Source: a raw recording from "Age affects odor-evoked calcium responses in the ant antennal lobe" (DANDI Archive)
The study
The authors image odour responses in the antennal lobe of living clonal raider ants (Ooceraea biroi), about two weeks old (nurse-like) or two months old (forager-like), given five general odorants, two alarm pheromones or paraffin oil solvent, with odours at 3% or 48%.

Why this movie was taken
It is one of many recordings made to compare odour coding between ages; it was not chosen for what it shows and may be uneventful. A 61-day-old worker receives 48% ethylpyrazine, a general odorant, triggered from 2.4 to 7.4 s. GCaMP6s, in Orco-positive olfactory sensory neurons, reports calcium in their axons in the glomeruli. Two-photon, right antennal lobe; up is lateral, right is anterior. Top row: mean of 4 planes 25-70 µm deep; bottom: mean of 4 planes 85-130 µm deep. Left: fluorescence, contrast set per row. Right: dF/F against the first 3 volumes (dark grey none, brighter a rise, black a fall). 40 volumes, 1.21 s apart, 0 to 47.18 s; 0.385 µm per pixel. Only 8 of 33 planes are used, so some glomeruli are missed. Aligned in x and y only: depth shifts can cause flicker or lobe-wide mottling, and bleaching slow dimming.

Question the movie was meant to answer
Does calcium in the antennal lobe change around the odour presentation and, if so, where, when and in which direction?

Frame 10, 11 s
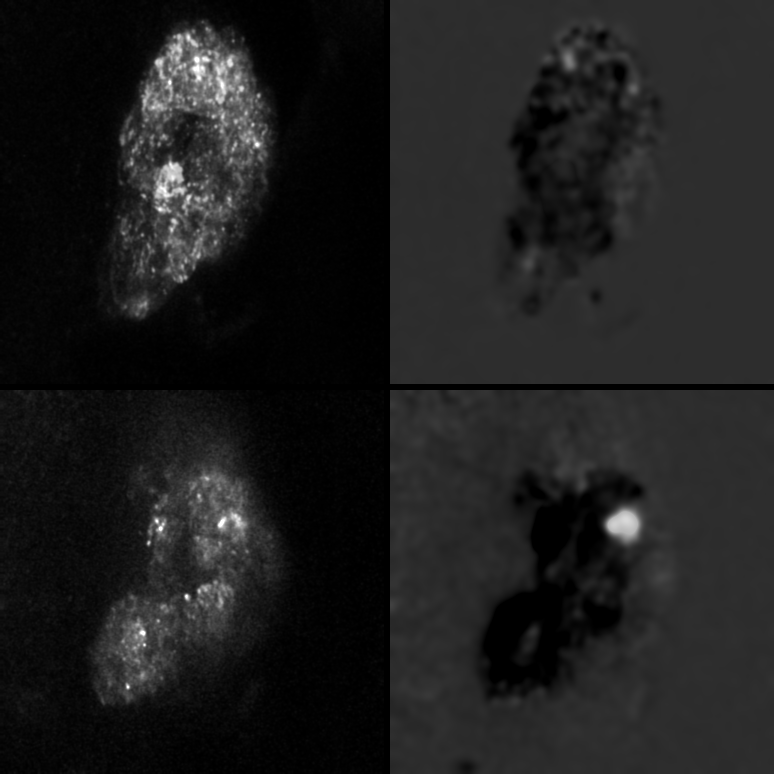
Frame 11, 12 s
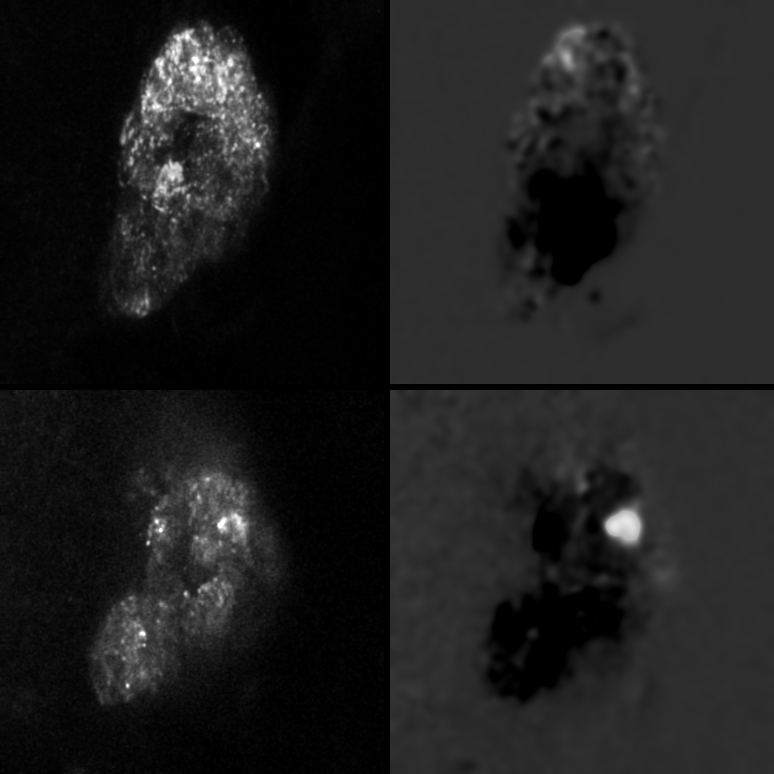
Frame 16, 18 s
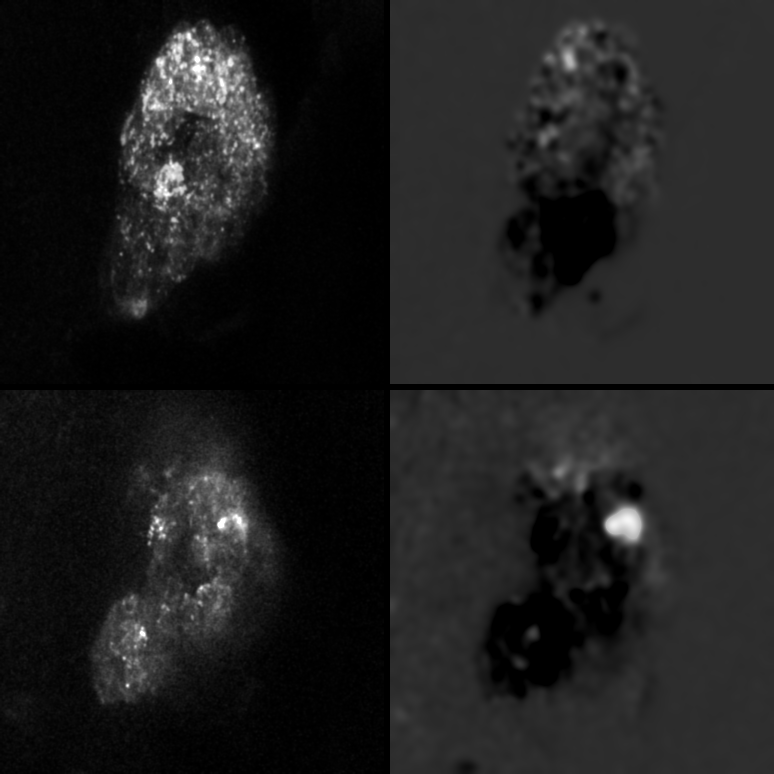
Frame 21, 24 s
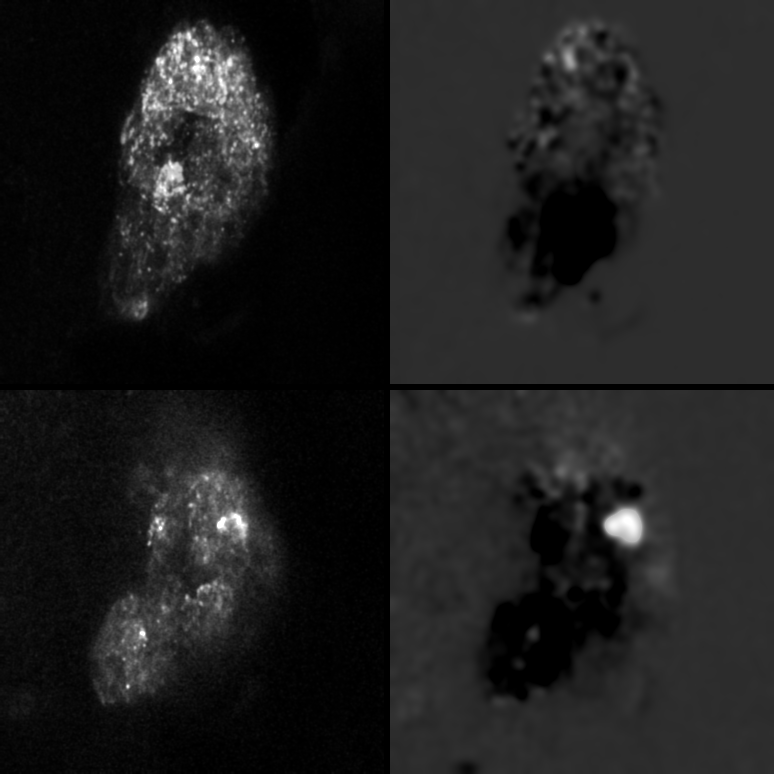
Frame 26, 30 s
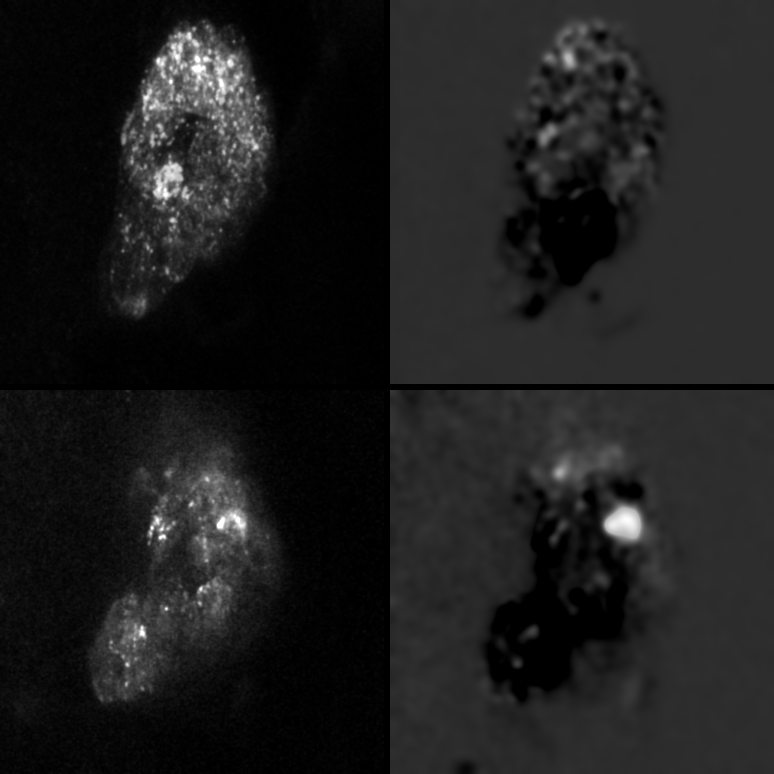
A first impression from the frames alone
Presynaptic calcium stays high for about 40 s after a 5 s odour trigger. The frames show this glomerulus rising by 7 s and staying bright to 47 s in both dF/F and raw fluorescence, at about 165-170% above baseline at the end. GCaMP6s decay alone lasts a few seconds, and insect olfactory neurons usually adapt, so a plateau this long is unexpected. Retained ethylpyrazine, a weakly adapting receptor, slow calcium extrusion or store release could each sustain it (inference). A settled depth shift may inflate the level, but the response reached about 150% before the 11 s disturbance.

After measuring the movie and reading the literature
Odour response outlasts a five-second puff
In an ant's smell centre, one cluster of smell-neuron endings lit up around the end of a five-second puff of ethylpyrazine and was still bright when recording stopped about 40 seconds later; a similarly placed cluster did so in a second ant, but odour lingering at the antenna was not measured, so the cause is unknown.

What is missing comes first. Odour at the antenna was not measured, no solvent movie was available, and I could not register the movie in depth. The sustained signal is seen; its cause is not tested.

A glomerulus at the front outer edge of the lobe brightens when the ant is given ethylpyrazine and does not turn off. In raw fluorescence recovered from the display it is flat until 4.8 s, clearly up at 7.3 s, doubled by 9.7 s, and peaks near +150% at 24 s; the last three volumes average +121%. Crops show a discrete ring of terminals.

The main worry is the shift near 11 s, when the lobe dims by 23% and stays dim. It cannot be the source, since the response was already +117% while the lobe was steady, and the pattern afterwards correlates at 0.98. It could still alter the later level: the glomerulus spans about one sampled plane. The reader's percentages are somewhat high for a whole-glomerulus mean.

The fast rise and lasting signal occur in 2 of 3 ants given this odour. In the second, a similarly placed ring starts in the same volume, reaches +140% and ends at +106%, or +74% without clipped pixels, as its lobe dims gradually. In the third, a similarly placed glomerulus starts later, at 10.9 s, and lasts, while two early foci fall to about a third and partly recover. The main ant's other ethylpyrazine trial is unreadable, and begins with the glomerulus bright. The alarm pheromone gave nothing similar at this place in 2 trials, though one produced a long response elsewhere.

GCaMP6s is too fast to explain the duration (established knowledge). A 48% source and onsets several seconds after the trigger make lingering vapour plausible, and the post-odour period is probably nearer 35 s. Differing persistence within one trial argues only mildly against common clearance, because thresholds differ and the falling foci recover.

That such a plateau is unexpected is too strong. Fly receptor terminals hold calcium for minutes while odour persists, although firing adapts, and some odorants lock fly receptors into minutes of firing after half a second, likened by the authors to earlier pyrazine ligands. A supersustained pyrazine receptor is an attractive but untested reading here.

The source paper integrates focal responses to the end of trials and notes a slower decline for 3-hexanone with age, but its text does not report this ethylpyrazine response. I judge it a probably real observation of a known kind, in 2 of 3 ants.

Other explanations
1. Depth shift supplies or props up the plateau: about 9%. For: a lasting 23% lobe drop at 10.9 s in main; this glomerulus is bright at 0 s at another depth in the same ant, so some depths may simply look brighter; rec_16048321's deep row also drifts. Against: the response was +117% before the shift, with the same pattern after it.
2. Lingering odour alone: about 40%. For: 48% source, rise continuing to 15-24 s, no odour measurement given, long response to another odour in rec_16043074. Against, weakly: in rec_16037497 two early foci fall from about 1.1 to about 0.3-0.4 while another glomerulus stays near 1.1, but those foci then partly recover and threshold differences could explain it.
3. Slow receptor termination or weak adaptation: about 30%. For: precedent in flies. No direct test here.
4. Slow calcium clearance, store release or presynaptic facilitation: about 10%; untested.
5. Indicator kinetics or saturation: below 3%; clipping flattens a peak but cannot hold a signal up.
6. Spontaneous bright state unrelated to odour: about 5%. For: bright at 0 s in rec_16046176. Against: same onset volume in two ants.
The remaining few per cent is unassigned.

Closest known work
Nearest opened: PMC4735300 (passages read). In Drosophila Or42b neurons a 0.5 s odour pulse causes tonic firing for minutes, receptor- and ligand-specific; the authors liken it to pyrazine ligands of Or33a and Or59b, citing Montague et al. 2011. Same: response far outlasts a brief pulse. Differs: spikes in fly sensilla, other odorants, receptor tested. Left as new: an ethylpyrazine case seen as terminal calcium in one anterolateral glomerulus of 2 of 3 ants, without the odour or receptor test.
PMC3116233 (Montague 2011, "some supersustained"): tried, not open; known only from title and that citation; probably closer still.
PMC3150595 (Turner 2011, ultra-prolonged activation of mosquito CO2 neurons): tried, not open; title only.
PMC6581506 (passages read): calcium in fly receptor terminals stays sustained for 2 min of stimulation although firing adapts; a slow decay outlasting the stimulus is noted in DL1 and DM6. Differs: odour mostly still present.
PMC5960692 (passages read): prolonged post-odour calcium in fly receptor axons, but rapid fall of positive responses in most glomeruli.
PMC11265976 (source, read): slower decline of 3-hexanone response in PGb with age; different odour and glomerulus.
PMC10334690 (id tried from memory for the earlier ant paper): not in the open collection, so prior reporting there cannot be excluded.

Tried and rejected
Bleaching, display scaling and saturation were checked and rejected as the cause; depth shift is rejected for the onset but not wholly for the later level.
Projection: the picture is a mean of 4 planes 15 µm apart, and the ROI is about 14 µm across, so it is sampled in about one plane. The averaging dilutes the response and cannot create a local rise with a still lobe, but a change in depth can alter its apparent level. All 40 volumes were used; no excerpting.
Measurements against: all recordings lose lobe fluorescence; a patch touching the glomerulus in rec_16048321 rises and falls back near baseline; excluding saturated pixels its end is only +0.74 (24% of ROI clipped); raw signals at the end are 0.81 (main) and 0.76 (rec_16048321) of peak, so "plateau" includes slow decline; the third ant starts late (10.9 s).
Registration of same-ant movies to main reached only 0.77-0.87; rec_16046176's baseline is spoiled (volume 2 correlation 0.71) and its widespread rises were discarded as motion. No cleanly fast-decaying responder was found as an in-trial clearance control; most patches were edges or motion (part of a check's list was cut). Glomeruli are matched between ants by position and ring shape only.

